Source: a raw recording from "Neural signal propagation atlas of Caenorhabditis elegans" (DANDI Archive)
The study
The authors activate single head neurons one at a time with a cell-sized two-photon spot, usually about every 30 s, while imaging calcium across the head, and compare how activity spreads with the anatomical wiring.

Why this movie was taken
It is one of many recordings collected to build the atlas; nobody chose it for what it shows, so it may be uneventful. An immobilized, awake L4 hermaphrodite (AML462, wild-type background) expresses nuclear GCaMP6s and the light-activated actuator GUR-3/PRDX-2 in its neurons. Left: fluorescence; small spots are neuronal nuclei, brighter with more calcium; much larger blobs are probably not neurons. Right: dF/F against the first 7 s, orange up, blue down, saturating at ±100%, each frame averaged with the one before. A ring marks the laser's aim from 3 s before a pulse, red during it: AVER at 7.3-7.8 s, AVEL at 58.6-59.1 s (the clip ends during this pulse). A flash only during a pulse can be artefact. Each frame is a maximum projection of about 25 planes, 2 per second, 0-58.99 s, so depth is lost. No motion or bleaching correction; movement gives paired orange and blue edges. Scale not recorded; the view may be rotated or mirrored.

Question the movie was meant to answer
Does calcium change in the targeted neuron or in other neurons after the pulse, and if so where, when and in which direction?

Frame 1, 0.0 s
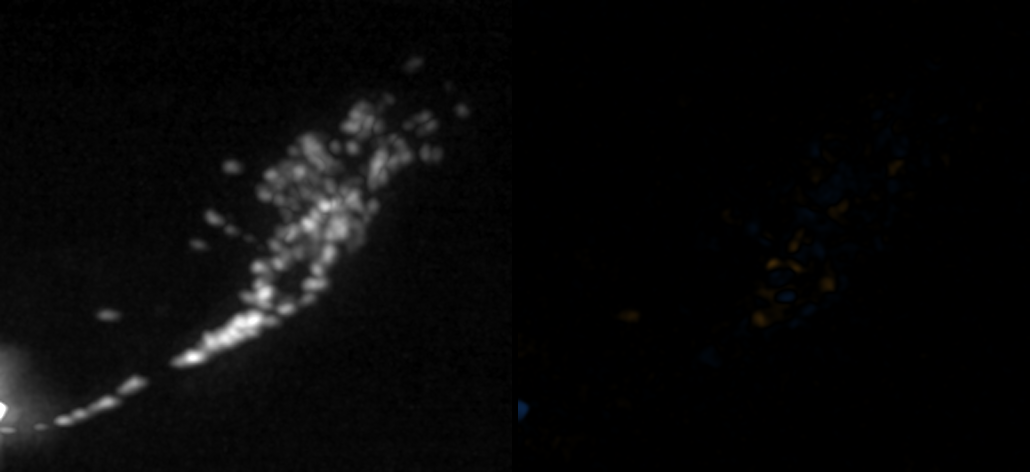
The filmed system is the worm's head nervous system, seen through the nuclei of its neurons: crowded ganglia around the nerve ring, where the neurites contact each other, and a tapering file running away from them, probably the retrovesicular ganglion leading into ventral cord motor neurons. That file suggests the nose lies at the opposite end. The large glare at the posterior edge is probably not neuronal.

Most C. elegans neurons signal with graded potentials, through chemical synapses, gap junctions and released neuropeptides. Depolarization opens voltage-gated calcium channels, and nuclear GCaMP6s reports the resulting calcium rise with a lag of around a second or more. Resting brightness also depends on expression, so bright nuclei are not necessarily active.

The laser will drive GUR-3/PRDX-2 in AVER, then AVEL, the paired command interneurons that, from other work, promote backward movement. Their wiring reaches AVA and the A-type motor neurons, so these are candidate followers if activity spreads.

For now no pulse has been given, and the network sits near its reference level. Faint gains and losses, mostly in the posterior ganglia, show modest ongoing fluctuations at most; several lie side by side, so slight movement could explain them. No coordinated network event is evident.

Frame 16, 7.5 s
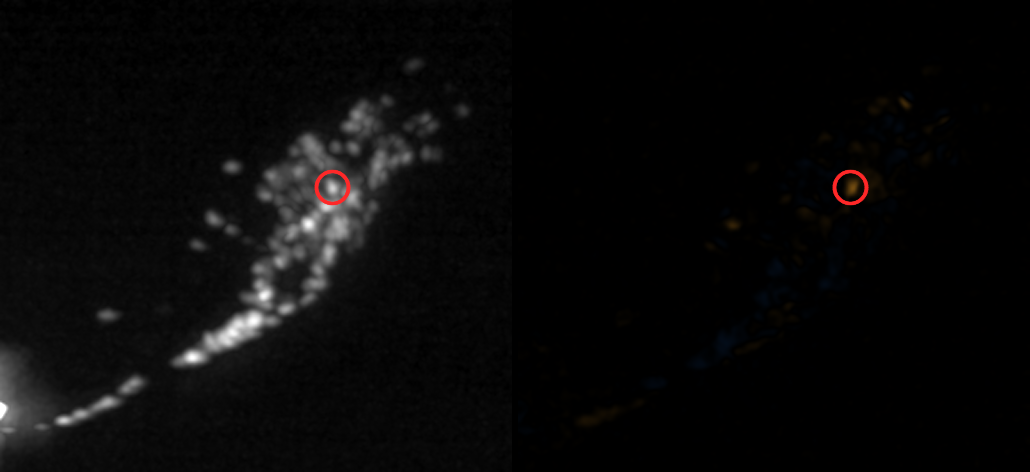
AVER brightens while the laser is on it: its nucleus was dim at 5 and 6 s and now reaches well over twice its resting signal. From other work, light acting on GUR-3/PRDX-2, probably through peroxide, depolarizes neurons and lets calcium in. The brightening fits the start of that response, but part or all of it could be GCaMP excited directly by the laser, especially since nuclear calcium signals normally lag. If calcium has really risen, AVER should stay bright after the pulse. A neuron immediately beside AVER is also about a third brighter; within a diffuse haze, that could be scattered light or an early response.

Before the pulse, the network stayed close to baseline, with one possible exception. A small, dim nucleus near the anterior end begins to brighten at 6.5-7.0 s, before the laser or just as it starts, so this cell is a poor candidate follower. Slight movement at the same moment may contribute.

The retrovesicular ganglion is slightly dimmer, with paired edges, so displacement is likelier there than signalling from AVER.

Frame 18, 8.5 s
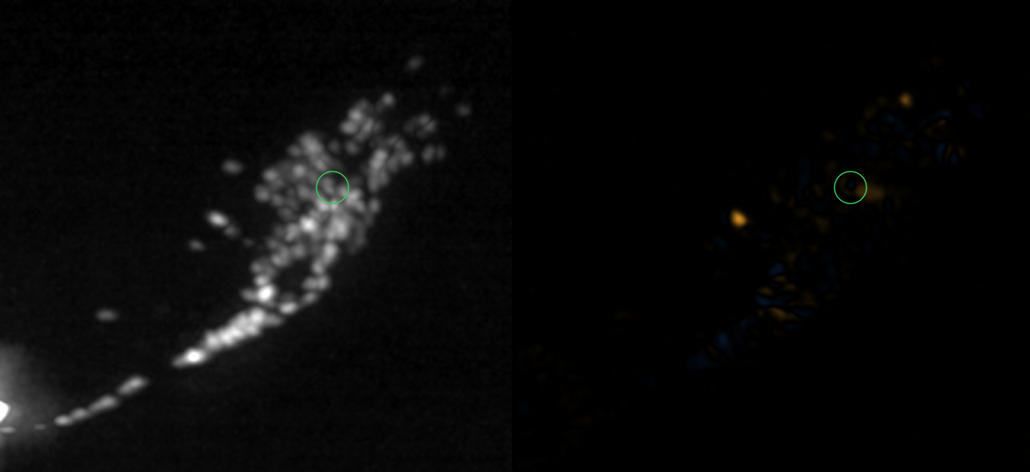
AVER does not hold a calcium rise. Its nucleus is already at or slightly below its resting level in the first volume after the laser stops; its change lingers at 8.0 s only because frames are averaged. GCaMP6s releases calcium over seconds, so this rapid loss makes the earlier brightening mostly, perhaps wholly, laser-excited fluorescence. AVER may still have depolarized without raising nuclear calcium detectably.

The neuron immediately beside AVER behaves differently. It stays about a third above rest in both volumes after the pulse, when no laser light remains to scatter, so its calcium has probably risen. So early an onset fits direct stimulation at the edge of the spot, or very fast electrical input. The broader haze largely disappears with the laser.

A neuron set apart from the main ganglia, posterior to AVER, now brightens clearly, and the small anterior nucleus jumps further, continuing a rise that started at or before the pulse. The posterior nucleus has shifted slightly and paired edges have appeared elsewhere, so movement contributes to some changes. The retrovesicular ganglion shows no increase.

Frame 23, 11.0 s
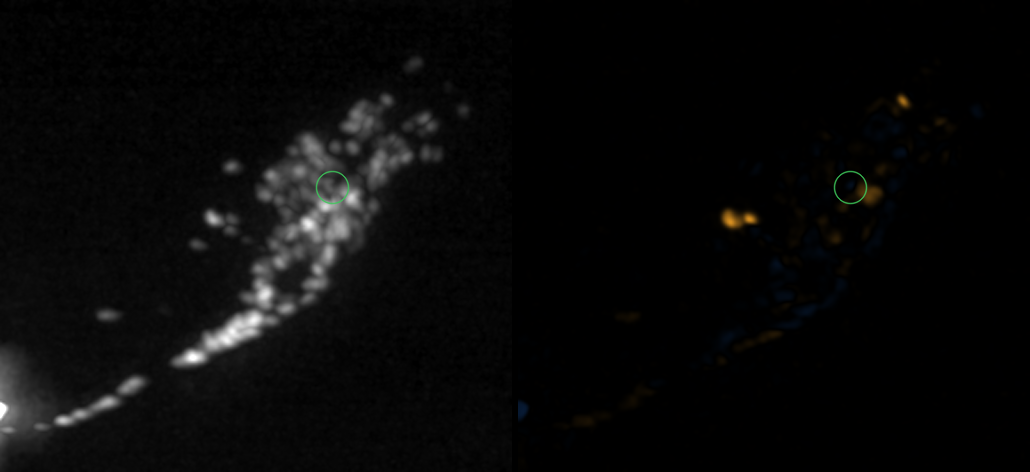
The neuron immediately beside AVER is a real calcium responder. Its signal never returned to rest after the pulse: about 35% above rest at 8-9.5 s, it strengthens to nearly 60% by 11.0 s, more than 3 s after the laser stopped. Scattered light cannot last that long. The neuron may be receiving input from AVER, but at this distance and with so prompt an onset it could have been stimulated directly, or be AVER itself if the aim was slightly off. The nucleus inside the target shows no rise and is slightly dimmer than before.

The posterior isolated neuron more than doubles its signal by 9.0-9.5 s and stays high; a nucleus next to it, almost invisible at rest, appears at 9.0-9.5 s and stays bright. Their persistence in compact nuclei favours calcium over movement. The small anterior nucleus also remains roughly twofold above rest. Paired edges through the posterior ganglia were strongest around 9.0-9.5 s and then subsided, fitting a brief movement. The retrovesicular ganglion shows only thin paired edges, so motor neuron recruitment is not evident.

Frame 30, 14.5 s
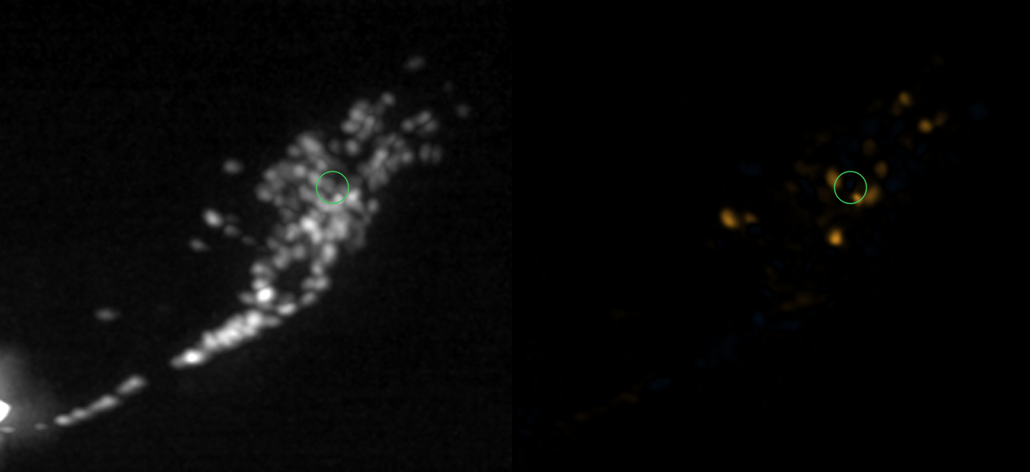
A small, scattered set of neurons is now gaining calcium, about 3-7 s after the pulse. The clearest lies in the ganglion posterior to AVER: it starts to rise at about 10.5 s, is about half above rest at 11 s and roughly doubles its signal by 14 s. The responder beside AVER keeps rising until about 13 s and stays high, a nucleus on AVER's opposite flank joins from about 12 s, and by 13.5 s a second anterior nucleus is distinct beside the earlier one. These compact signals persist with little paired dimming, so calcium explains them better than movement.

Such staggered ramps fit graded, multistep synaptic signalling or slower neuropeptide release, but also a spontaneous change in network state; one pulse cannot separate these. The center of the target still shows no rise, although a small spot appears at its rim.

The isolated posterior neuron and especially its companion are weakening while holding position, like decaying calcium transients. The retrovesicular ganglion stays flat or slightly dim, so recruitment is selective, with no evident motor neuron activation.

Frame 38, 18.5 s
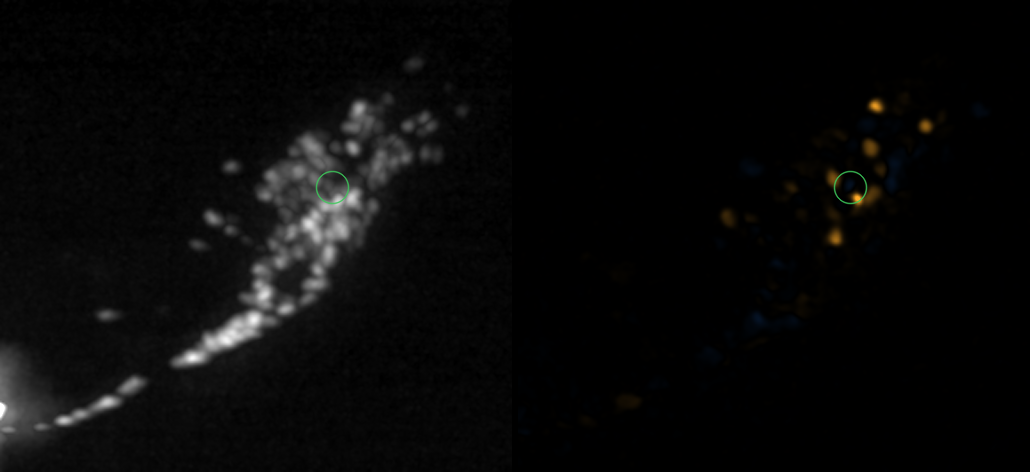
Calcium activity is changing hands among the anterior neurons rather than spreading through the whole network. One neuron begins to rise at about 15 s, is well above rest by 16 s and climbs through 18.5 s, while the first member of the earlier anterior pair fades almost completely. Both are visible at 16-16.5 s, so these are two cells, not one that moved. A second neuron, between them and AVER, ramps up until about 18 s. Onsets 7-9 s after the pulse are late for a direct synaptic response. Slow peptide signalling or multistep recruitment could reach them, but spontaneous activity is at least as plausible.

The small nucleus at the target's rim strengthens until about 16 s and then holds, as does the neuron in the ganglion posterior to AVER, so some cells sustain calcium. The target's center still shows no rise. The isolated posterior neuron decays after 15 s, supporting a calcium transient. Faint dimming near the anterior cells could be inhibition or slight displacement; paired edges at 17 s show brief movement. The motor neuron file shows no sustained recruitment.

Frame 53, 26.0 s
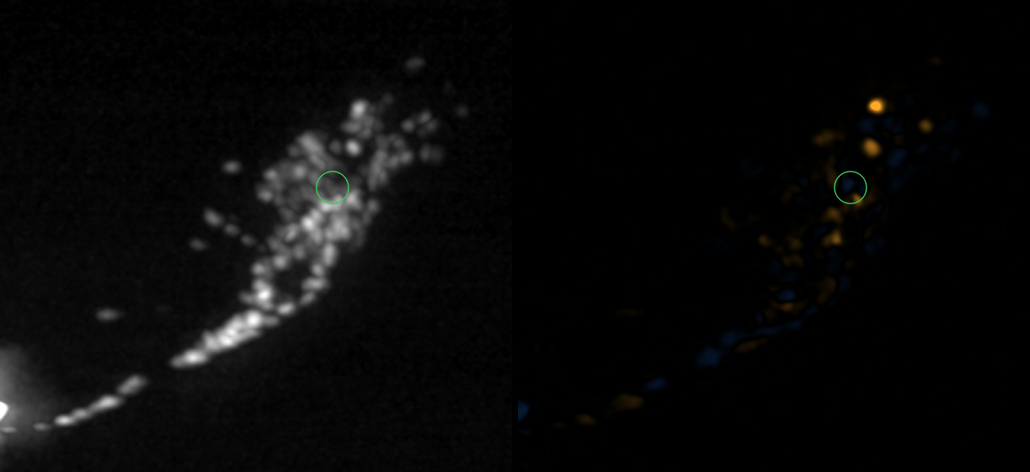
Activity is separating into a sustained anterior response and a fading one around AVER. The late-rising anterior neuron climbs until about 20-21 s, more than tripling its signal, and then holds a strong plateau through 26 s, while the remaining member of the earlier anterior pair declines slowly. Maintained depolarization with continuing calcium entry probably sustains the plateau, since GCaMP6s decay alone should have lowered it over these 5-6 s. Whether input or the cell's own conductances hold it there is unknown. The neuron between it and AVER fluctuates but stays elevated.

Near AVER, the small rim nucleus peaks around 20 s and then weakens, and the responder beside it fades from about 22 s, as expected when calcium is cleared. The opposite flank nucleus dips at 26 s together with paired edges, so movement probably contributes. The neuron in the ganglion posterior to AVER has lost about a quarter or more of its peak, and the isolated posterior neuron is nearly back to rest. AVER's own nucleus is about a fifth dimmer than before its pulse. The motor neuron file still shows no clear recruitment.

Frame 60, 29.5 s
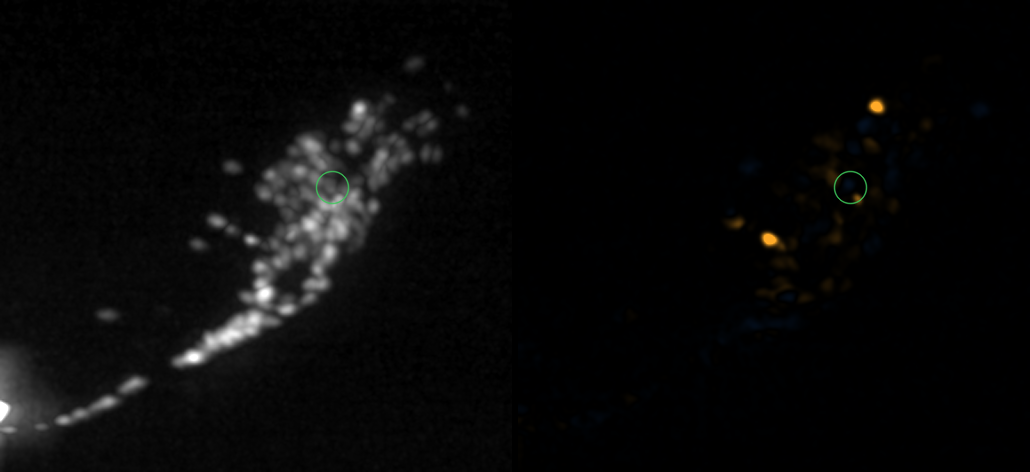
A new neuron is now undergoing a large calcium rise, while the sustained anterior neuron holds its plateau. The newcomer lies posterior to AVER, at the inner end of a short row of nuclei beside the main ganglia. It is barely raised at 26 s, climbs clearly by 27 s and is strongest at 29.5 s, its nucleus brightening in place. That steady ramp is best explained by prolonged depolarization and calcium entry. Starting some 19 s after the pulse, it is more likely spontaneous, or part of a slow network shift, than a direct response to AVER. The row's outer end is the isolated posterior neuron that was active earlier; its faint signal at 29.5 s is no larger than its frame-to-frame variation and could be movement.

The neuron in the ganglion posterior to AVER declines gradually, consistent with calcium clearance. The intermediate anterior neuron fluctuates, then drops abruptly at 29.5 s together with a smaller anterior nucleus; that is fast for GCaMP6s, so movement probably contributes. The motor neuron file's dimming largely faded by 27-28 s without any activation, favouring displacement over inhibition.

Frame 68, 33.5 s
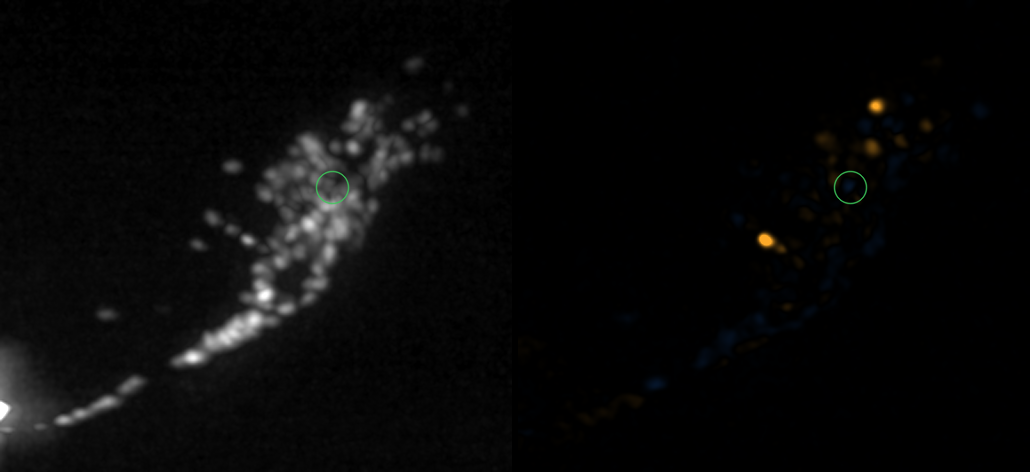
Two neurons now hold high calcium while most of the network stays near baseline. The newcomer in the short row keeps climbing until about 30.5 s, when its nucleus is around five times brighter than at rest, and then fluctuates at that high level through 33.5 s. The dF/F display saturates and hides this further climb. Several seconds near the maximum suggest continuing depolarization and calcium entry. The sustained anterior neuron stays elevated but is slightly weaker by the end.

The intermediate anterior neuron returns from about 31 s and strengthens by 33 s, as does a smaller anterior nucleus. Their joint return supports movement as the cause of their abrupt loss at 29.5 s, although renewed calcium entry may add to it. The row's outer-end signal fades by 32 s, so it was probably movement.

Around AVER, the rim nucleus's signal has nearly gone, and the target's center is about a quarter dimmer than before its pulse. A nucleus near the anterior tip has lost about 40%, a slow fall in a compact nucleus that keeps its place; lower calcium is possible, though drift in depth is not excluded. The motor neuron file dims with thin bright edges from 33 s, fitting displacement better than inhibition.

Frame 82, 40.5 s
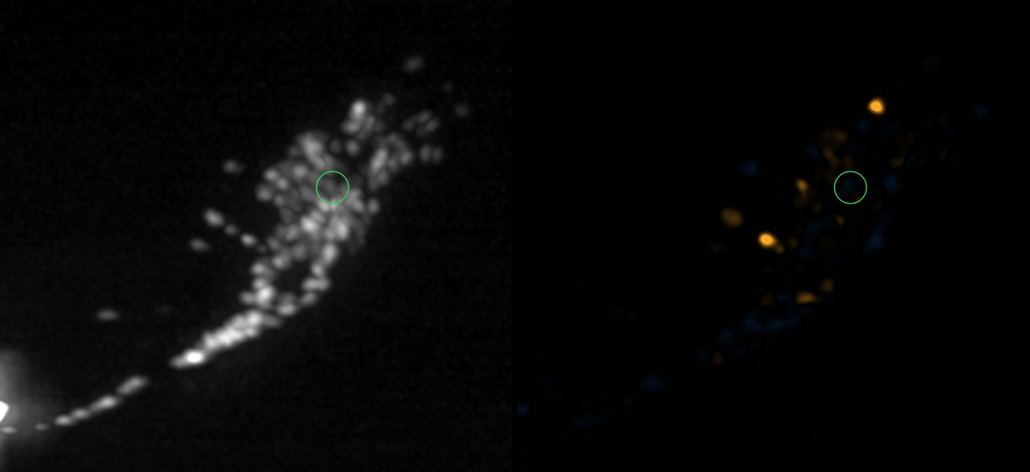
The calcium plateaus are diverging, and activity is appearing again in another cell of the short row. The inner-end neuron is past its peak: its nucleus is brightest around 34.5 s and has lost about a third of its rise by 38-40.5 s, although its saturated dF/F remains high. Calcium is probably being cleared faster than it enters. The sustained anterior neuron is still strongly raised about 20 s after reaching its plateau, but at a level a fifth or so below its peak, so it is declining very slowly rather than holding exactly.

The neuron at the row's outer end, the isolated posterior cell active just after AVER's pulse, shows only thin edges at 36-37 s, then fills in from 38 s and is clearly brighter by 40.5 s. This ramp favours calcium over displacement. It starts some 30 s after the pulse, so spontaneous activity is likeliest.

A neuron level with AVER but farther from the ventral side has also crept up by about a quarter, too slowly for movement. The intermediate anterior neuron fades after 34.5 s. New spots in the posterior ganglia are weak or edged with dimming, so movement may explain them. AVER's target and the motor neuron file show no activation.

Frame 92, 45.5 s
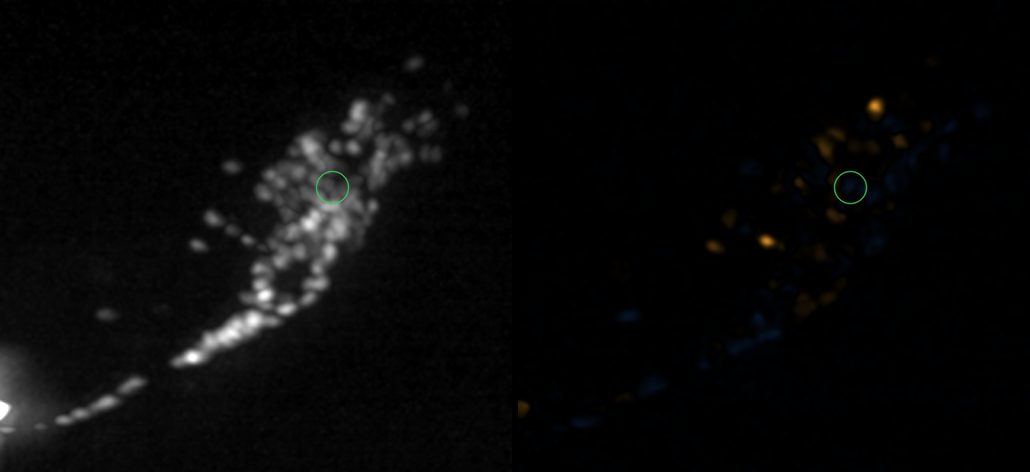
The two large calcium signals are now declining, while several smaller ones build slowly. The inner-end neuron of the short row continues down: its nucleus dims, and by 45.5 s it keeps less than half of its peak rise, so its dF/F has fallen below the saturated level. Gradual loss over about 10 s fits calcium being pumped out faster than it enters as depolarization wanes. The sustained anterior neuron is also weaker, at about two-thirds of its peak rise around 45 s, though volume-to-volume variation is large.

The outer-end neuron's signal nearly vanishes at 42-42.5 s, returns by 43-44.5 s, then dips again. Such reversals are too quick for GCaMP6s and show that shifting position distorts each volume. Averaged over several seconds, however, the cell stays some 20-50% above rest, so a weak calcium rise persists beneath the jitter. The neighbour outside the row also climbs, to about 40% by 45 s, and the neuron level with AVER but farther from the ventral side reaches a similar level. These gradual trends in compact nuclei favour calcium. Signals in the posterior ganglia and motor neuron file mostly flicker. AVER's target remains about a quarter dim, showing no delayed response.

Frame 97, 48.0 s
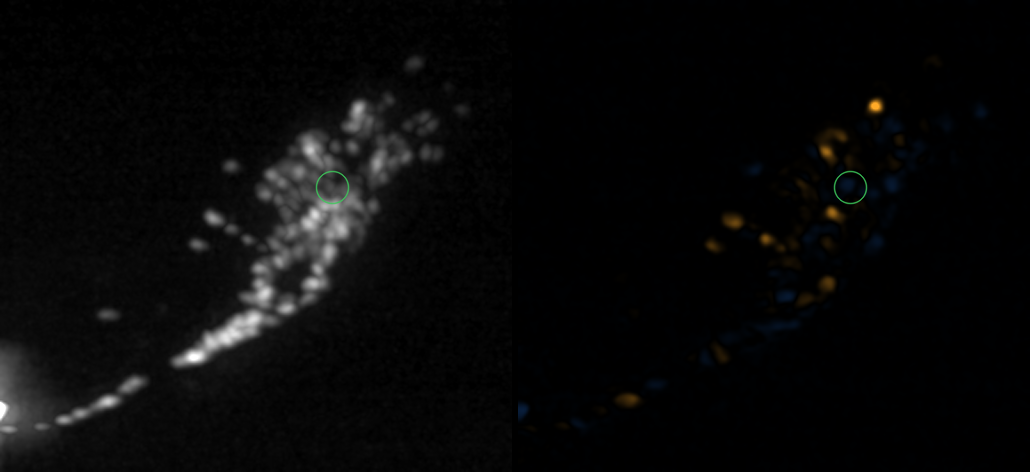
One large calcium signal is still fading while several modest ones continue to build. The inner-end neuron of the short row keeps losing signal, so calcium clearance continues some 13 s after its peak. The sustained anterior neuron is weak at 45-47 s and stronger again by 47.5-48 s, fluctuating around two-thirds to three-quarters of its peak rise; depolarization presumably still maintains most of its plateau.

Between 46 and 46.5 s the worm's head shifts slightly: a bright posterior ganglion nucleus abruptly dims and paired edges appear along the ventral cord file. The row's outer neighbour does not simply follow this shift, because it has been rising since about 42 s and is now over 50% above rest.

A neuron just posterior to AVER's target rises from about 46 s and stays at least half above rest by 48 s, and the neuron level with AVER but farther from the ventral side has reached a similar level. Both ramps outlast the shift, so calcium is likely. The intermediate anterior neuron stays at rest. One ventral cord nucleus is some 20% brighter while others nearby are dimmer, too small and mixed to show recruitment. AVER's target stays dim.

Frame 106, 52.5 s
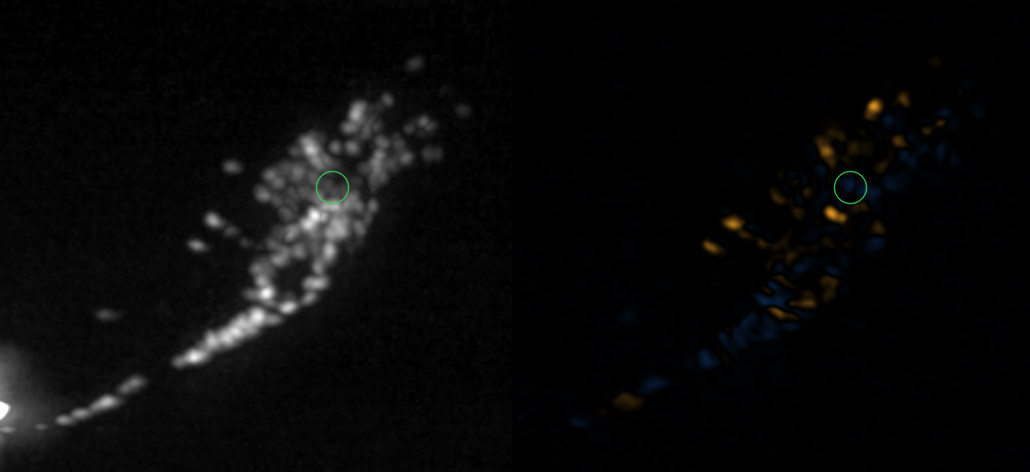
The head shifts back and forth over this interval, but several neurons gain calcium through it. The posterior ganglia and motor neuron file look alike at 48 and 51 s but different at 49-50 s, as expected if tissue moves away and returns. Across those movements, the neuron just posterior to AVER's target climbs to about 80-90% above rest, and the neuron level with AVER but farther from the ventral side reaches a similar peak at 50-52 s. The short row's outer-end neuron averages nearly double its resting signal, and the small anterior nucleus that was active around the time of AVER's pulse begins to rise again, from about 48 s. With onsets more than 30 s after the pulse, these rises are more likely spontaneous than driven by AVER.

The row's inner-end neuron briefly strengthens at 49.5 s, then is weak at 51 s and nearly lost by 52.5 s; shifts are superimposed on its slow calcium clearance. The sustained anterior neuron keeps its plateau through 52 s, and its drop at 52.5 s comes with a stronger movement that stripes the posterior ganglia with paired edges. The motor neuron file's dimming then is therefore not good evidence for inhibition. AVER's target remains dim.

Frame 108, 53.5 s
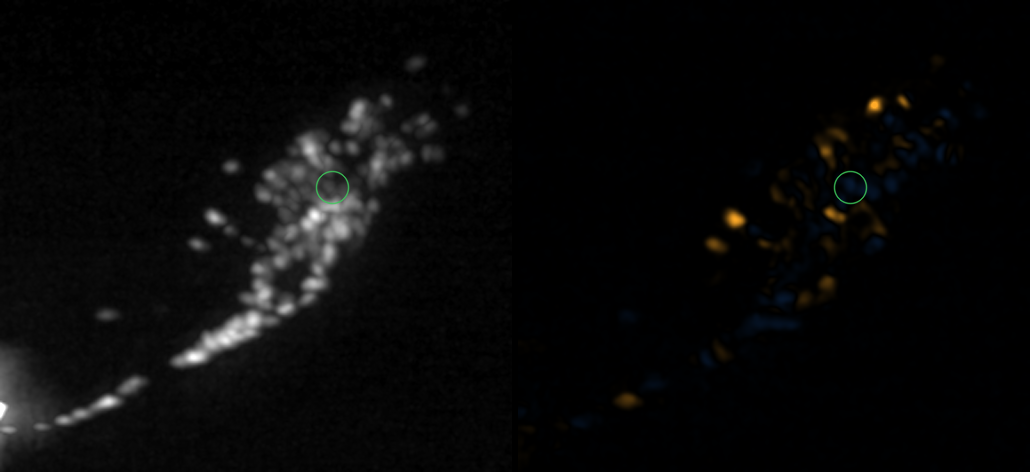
The head is settling back after the stronger movement at 52.5 s, and two neurons that were active around AVER's pulse are clearly active again. The small anterior nucleus has roughly doubled its signal, holding near that level from 53.0 s, and the outer-end neuron of the short row is also about twofold above rest at 53.0-53.5 s. Both have been climbing for several seconds, so calcium entry is likelier than displacement, although each volume still varies with position. No pulse has been given since AVER's, so this recurrence suggests ongoing network activity can recruit both cells.

The sustained anterior neuron recovers with the head, so its calcium plateau probably never ended, about 33 s after it was reached. The paired edges through the posterior ganglia subside over the same second, and the motor neuron file's dimming shrinks to patches, again favouring displacement over inhibition.

The neuron just posterior to AVER's target fluctuates but stays well above baseline. That variation is too fast for calcium clearance, so movement contributes. AVER's target stays dim.

